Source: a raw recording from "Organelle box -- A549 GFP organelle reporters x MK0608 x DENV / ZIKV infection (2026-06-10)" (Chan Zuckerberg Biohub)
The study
Live A549 human lung adenocarcinoma cells carrying a GFP organelle marker and an mCherry virus reporter are filmed with or without dengue or Zika virus, and with MK-0608, a chemical inhibitor of viral genome replication, or its solvent DMSO. Other movies with this marker show infected cells in DMSO and uninfected cells in either DMSO or MK-0608.

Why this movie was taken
It is the arm with dengue virus plus 30 uM MK-0608, collected as part of this systematic set; nobody chose it for what it shows. Top left: GFP-G3BP1, a stress granule marker (maximum projection that may not span the whole cell depth). Top right: label-free phase, one plane. Bottom left: mCherry pAL40, a dengue infection sensor; from general knowledge, such sensors are anchored in the endoplasmic reticulum and enter the nucleus when cut by the viral protease. Bottom right: merge, GFP green, mCherry magenta. Four frames, at 0, 6, 12 and 18 h after the first; filming began a few hours after virus was added, dose not given. 0.352 µm per pixel; gamma 0.7, fixed contrast, no bleaching, drift or focus correction. Cells can move, divide or detach unseen between frames.

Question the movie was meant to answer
In dengue-exposed cells given MK-0608, do the distributions of G3BP1 and of the sensor, and the cells themselves, change over 18 h, and if so how?

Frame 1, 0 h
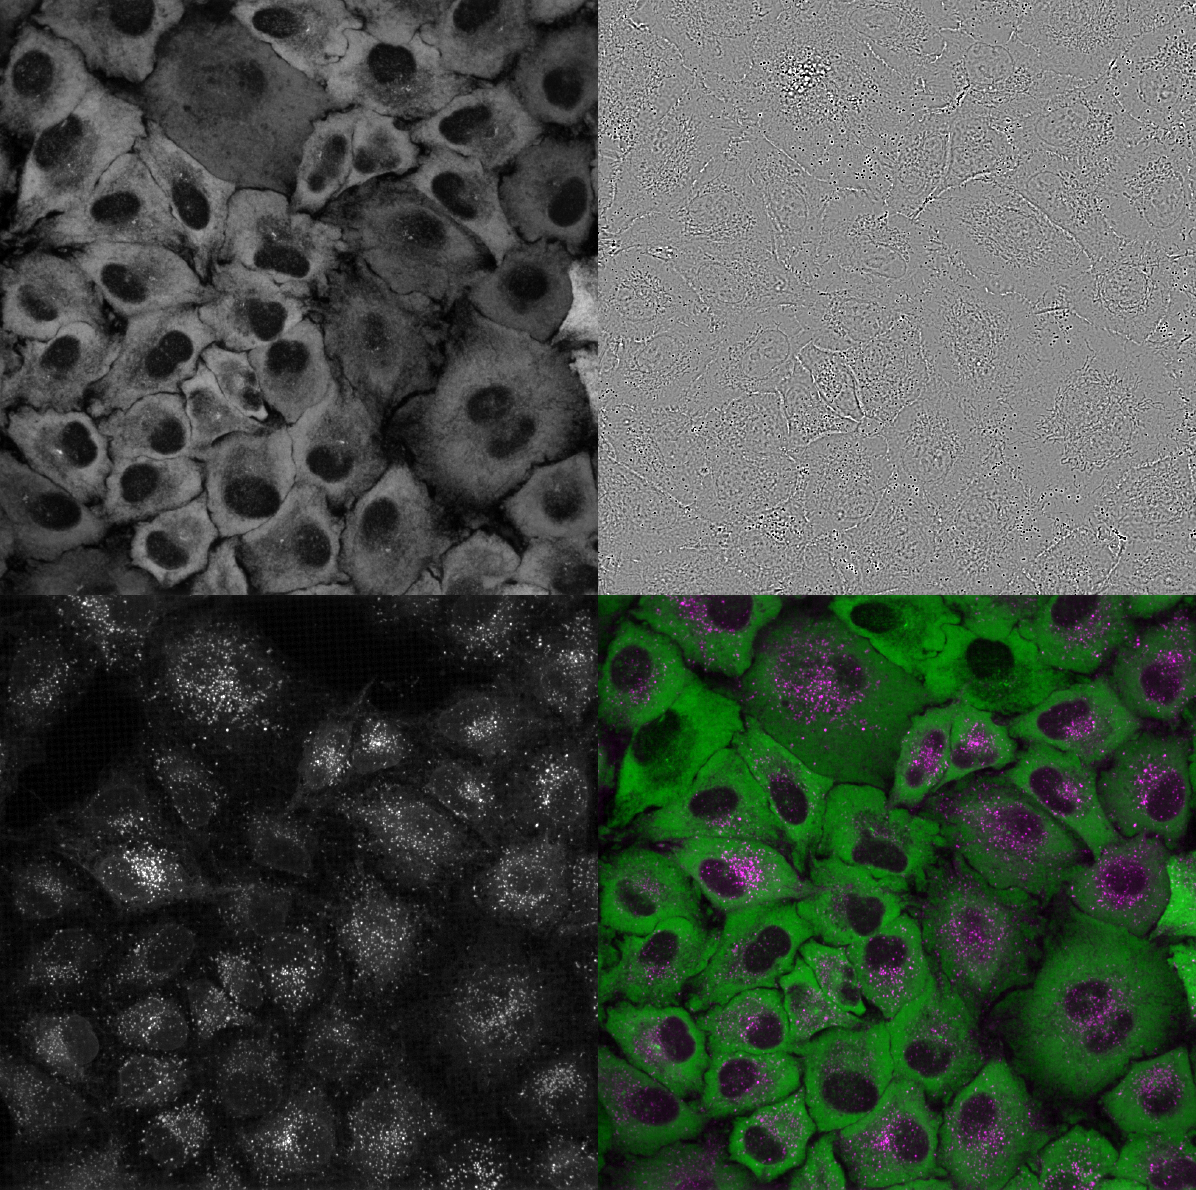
These A549 lung epithelial cells have a low-stress cytoplasm and show no clear sign of viral protease activity yet. G3BP1 is an RNA-binding protein that normally stays dispersed; when translation initiation stalls, untranslated mRNAs accumulate and G3BP1 condenses with them into stress granules. Here it fills the cytoplasm smoothly and is largely excluded from nuclei, with only sparse tiny specks near some nuclei, too few and small to suggest a stress granule response.

Dengue RNA is translated at the ER, where the NS2B-NS3 protease matures, and the sensor is expected to release mCherry to the nucleus when cut. Most nuclei are instead dark against perinuclear sensor puncta and a faint cytoplasmic haze. The puncta are probably lysosomes holding acid-resistant mCherry, or sensor aggregates. Some cells have almost no sensor, so they cannot report infection.

MK-0608, a nucleoside analogue, blocks the viral polymerase rather than entry or the first translation, so the test is whether protease stays too scarce to cut the sensor. Uncut sensor this early cannot distinguish drug action from early or absent infection. The monolayer is nearly confluent and well spread, including very large cells, one binucleate, consistent with the variable ploidy of this tumour line.

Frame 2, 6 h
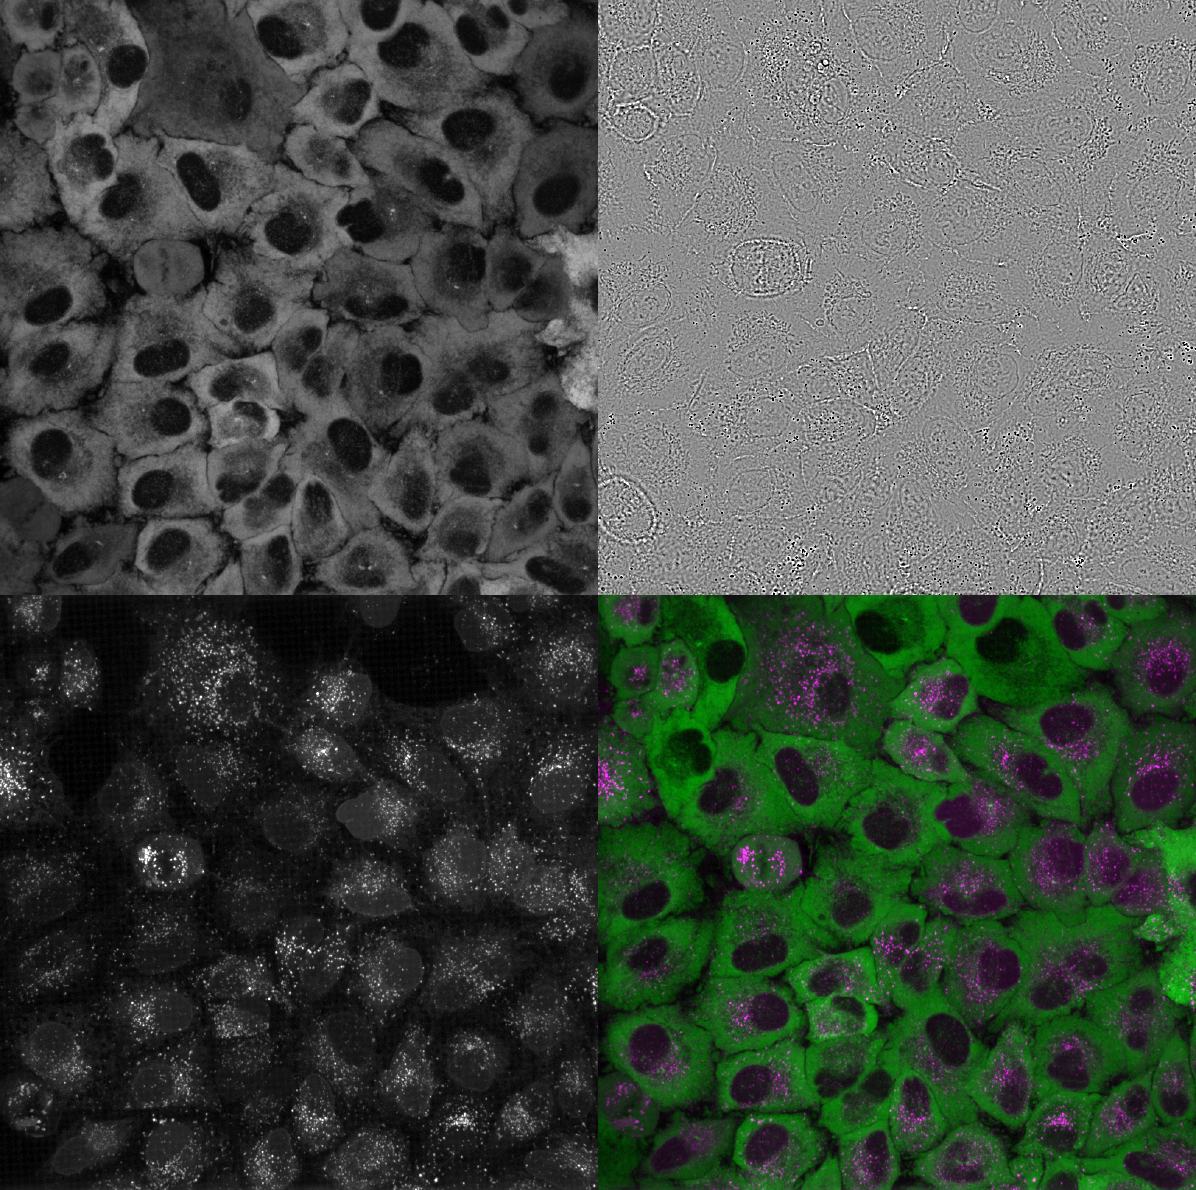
The layer keeps cycling while its cytoplasm stays free of stress granules. One cell has rounded up in metaphase: its chromosome plate excludes G3BP1, which fills the rest of the cell now that the nuclear envelope is open, and its sensor puncta sit on either side of the plate. That distribution fits vesicles gathering toward the spindle poles, as lysosomes often do, and supports the lysosome reading. A second cell, at the field's edge, is also rounded with a G3BP1-poor plate, so it too is in mitosis. Entry into mitosis argues against a general cell cycle block by virus or drug here.

The sensor has shifted only slightly. Some nuclei now carry an even mCherry haze as bright as, or brighter than, the cytoplasm around them, but only about five of 66 measurable nuclei exceed it twofold. Uninfected cells filmed in the same set show a weak haze in nearly as many nuclei at this time, so this haze alone is poor evidence of viral protease; basal cleavage, leakage or nuclear re-formation after mitosis could produce it. Dengue-infected cells in DMSO have already filled many nuclei by now, so release here is lagging, as expected if MK-0608 is holding protease down. G3BP1 remains smooth with sparse specks, so translation shows no sign of broad arrest.

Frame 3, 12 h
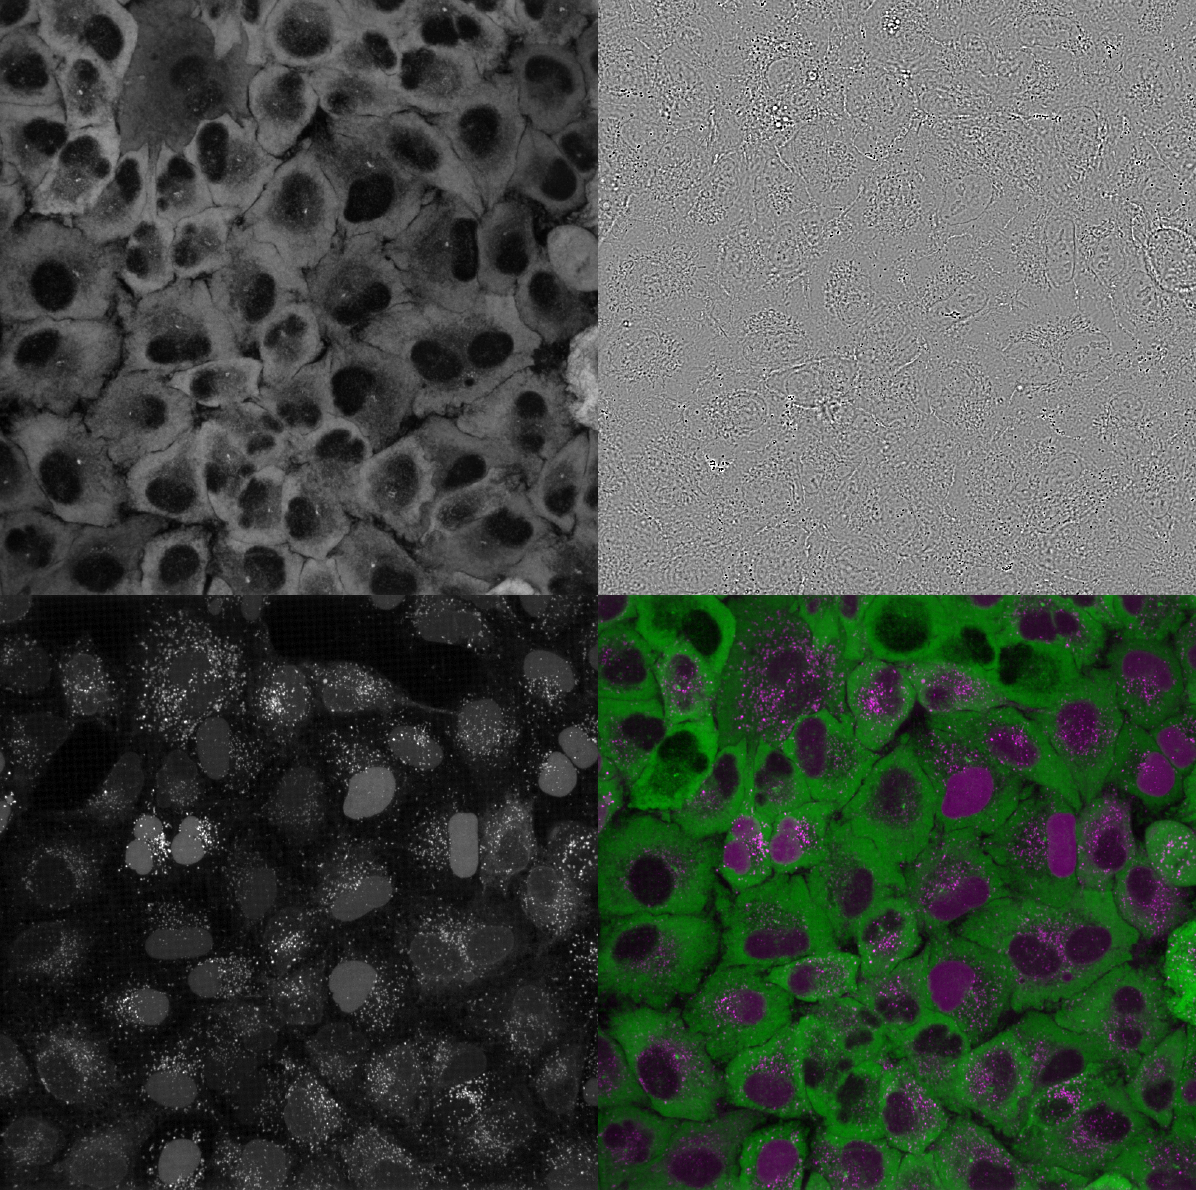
Nuclear sensor release has become clear in a subset of cells. About 20 of 66 measurable nuclei now hold an even mCherry fill more than twice their own cytoplasm, 15 of them more than three times, while neighbours stay dark or faint. G3BP1 is still excluded from the filled nuclei, so their envelopes are intact and mCherry is probably being imported and retained, which argues against simple leakage. Uninfected cells of the set, with or without MK-0608, have no comparable fills at this time, so basal cleavage is an unlikely cause. Infection of some cells fits: protease from incoming genomes, or from residual replication despite MK-0608, could cut sensor whose stable product accumulates. Infected cells in DMSO reached a similar state about 6 h sooner, so the drug probably delays release.

The metaphase cell has probably divided: two small neighbours near its position, separated by a clear border, share its bright puncta, and both have filled, two-lobed nuclei. Large spread cells are filled too, so recent division is unlikely to explain every case. Another rounded cell at the field's edge, filled by G3BP1 apart from a thin plate, shows that cells are still entering mitosis.

G3BP1 stays smooth, with one or a few compact juxtanuclear specks in many cells; uninfected cells carry such specks too, so they are not a response to virus. Even cells with released sensor form no stress granules and remain attached.

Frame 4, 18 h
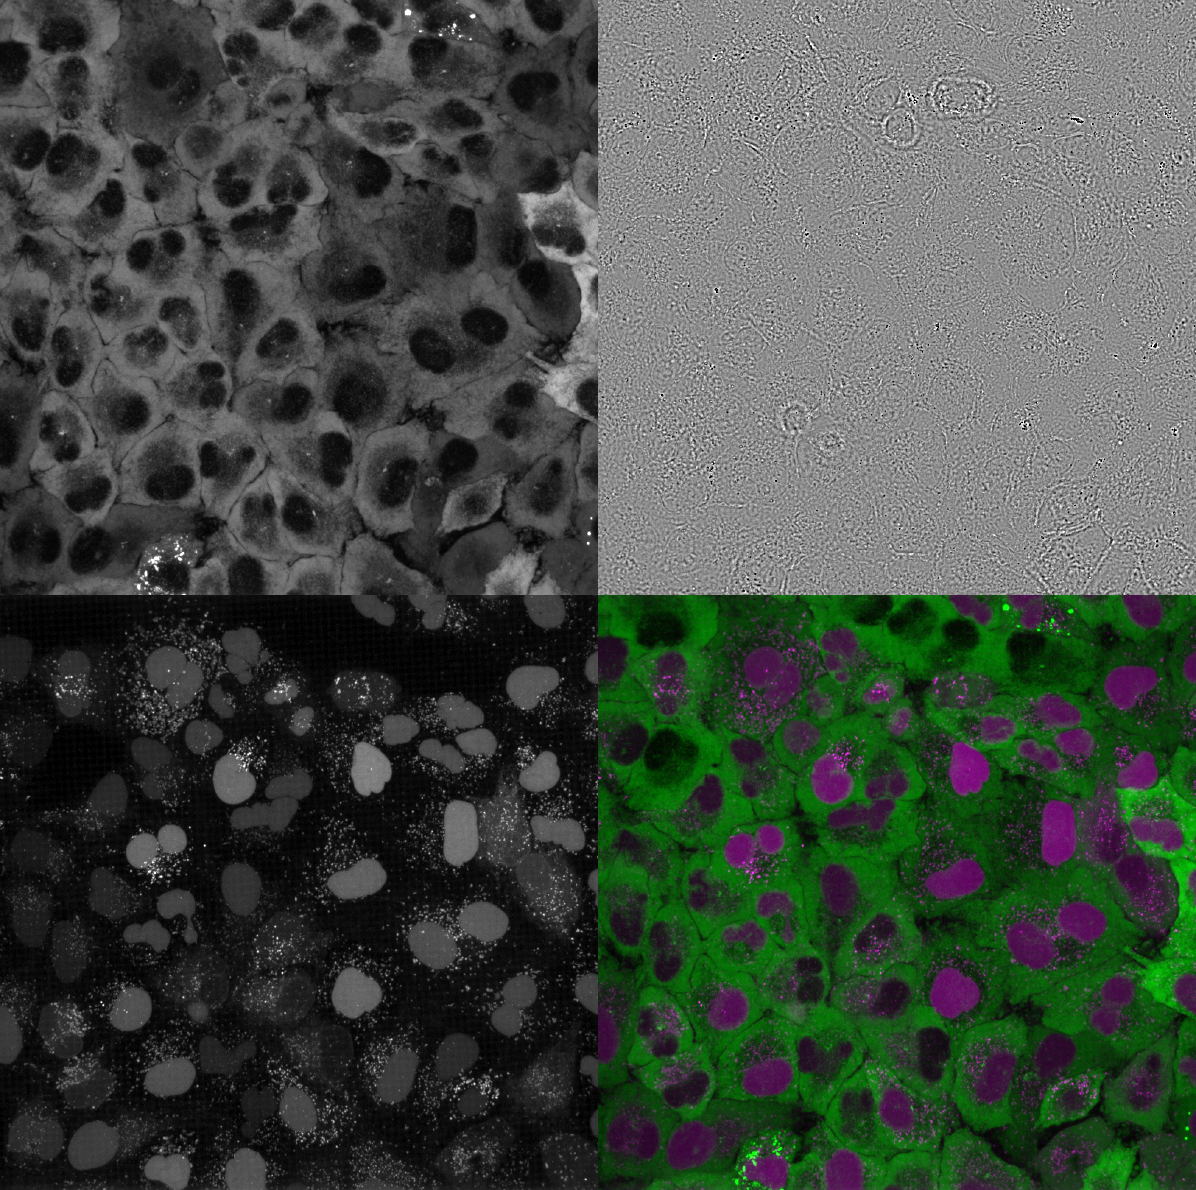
Sensor release has spread to most sensor-positive cells, and the first stress granules have appeared. About two thirds of measurable nuclei now exceed their own cytoplasm more than twofold. The large binucleate cell kept both nuclei while they went from dim to filled with mCherry, and the giant spread cell's nuclei filled too, so these cells probably gained signal without dividing. The cytoplasmic haze has fallen as nuclei filled, as expected if sensor is being cut and imported. Uninfected cells show neither change over the same 18 h, so viral protease is the best explanation, made from incoming genomes or from replication escaping MK-0608. The level resembles infected cells in DMSO at 12 h: the drug probably delays release without preventing it.

In one cell, G3BP1 has condensed into about 45 bright perinuclear granules. Its nucleus was already filled at 12 h while its G3BP1 was smooth, so release came first here. Another cell, and probably a third at the field edge, show fewer foci. PKR sensing double-stranded RNA and phosphorylating eIF2α could stall translation this way, though unrelated stress could too. Many cells with equally or more filled nuclei keep G3BP1 smooth, so release alone does not predict granules.

The layer stays nearly confluent, and one rounded cell is probably in mitosis. A cell near the putative daughters holds two filled nuclei, but these match the two-lobed nucleus of one daughter and the second may have moved away, so failed cytokinesis cannot be concluded.

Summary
Dengue RNA is translated at the ER, producing a protease that should cut the sensor and send mCherry to the nucleus. MK-0608 should block genome copying, leaving only protease made from incoming RNA. At 0 h most nuclei were dark, with sensor in perinuclear puncta, probably lysosomes or aggregates, and a faint cytoplasmic haze. At 6 h some nuclei carried a weak haze, barely beyond that of uninfected cells; by 12 h about a third of measurable nuclei exceeded their cytoplasm twofold, and by 18 h about two thirds, at very different levels. The large binucleate cell probably filled both nuclei without dividing, so gradual cleavage and nuclear retention fit better than mitotic mixing.

G3BP1 stayed dispersed and cytoplasmic through 12 h, apart from small specks also present in uninfected cells. At 18 h one cell had about 45 granules, and one or two others had fewer, consistent with stalled translation. The layer stayed nearly confluent and rounded, probably mitotic cells were present at 6, 12 and 18 h, so the population showed no widespread death or general cell cycle block.

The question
Yes, but unequally. The sensor changes most: nuclear signal is clear at 12 h and widespread at 18 h. Uninfected cells, in DMSO or MK-0608, kept nuclei near cytoplasmic level throughout, so basal cleavage or drug alone is an unlikely cause. Infected cells in DMSO reached comparable release about 6 h earlier, so MK-0608 probably delays rather than prevents it; only one field of that arm was compared. G3BP1 changes only at 18 h, condensing in two or three cells, whereas more than ten cells in the infected DMSO field had granules by then. Cells remain attached and keep dividing. The comparisons cannot separate protease from incoming genomes from replication escaping the drug, and cells lacking sensor cannot report.

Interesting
First, lobed or paired nuclei are common here, but uninfected cells show them too at 12 and 18 h, and their frequency shows no clear trend in this movie. Virus and drug are therefore unlikely to be the main cause; this line's instability or the imaging light could be. I am fairly sure of the shapes, unsure of the cause. Frequent imaging with a DNA and membrane label, with and without light, would test it.

Second, granules form in few cells, although many with equal or brighter nuclear mCherry have none. In the clearest case, release preceded granules by up to 6 h; in another field of this well, one cell had granules from the first frame with little sensor signal. Double-stranded RNA may exceed a threshold only in some, the virus may suppress granules, as reported for dengue (PMC6613768), or the stress may be unrelated. The mismatch is clear, its cause unknown. Staining for double-stranded RNA and phosphorylated eIF2α, and blocking PKR, would help.

Third, sensor puncta persist beside filled nuclei, while the cytoplasmic haze falls by 18 h in infected but not uninfected cells. The puncta may be a pool the protease cannot reach. I am fairly sure they persist, unsure of their identity. LAMP1 co-staining and a non-cleavable sensor would test this.

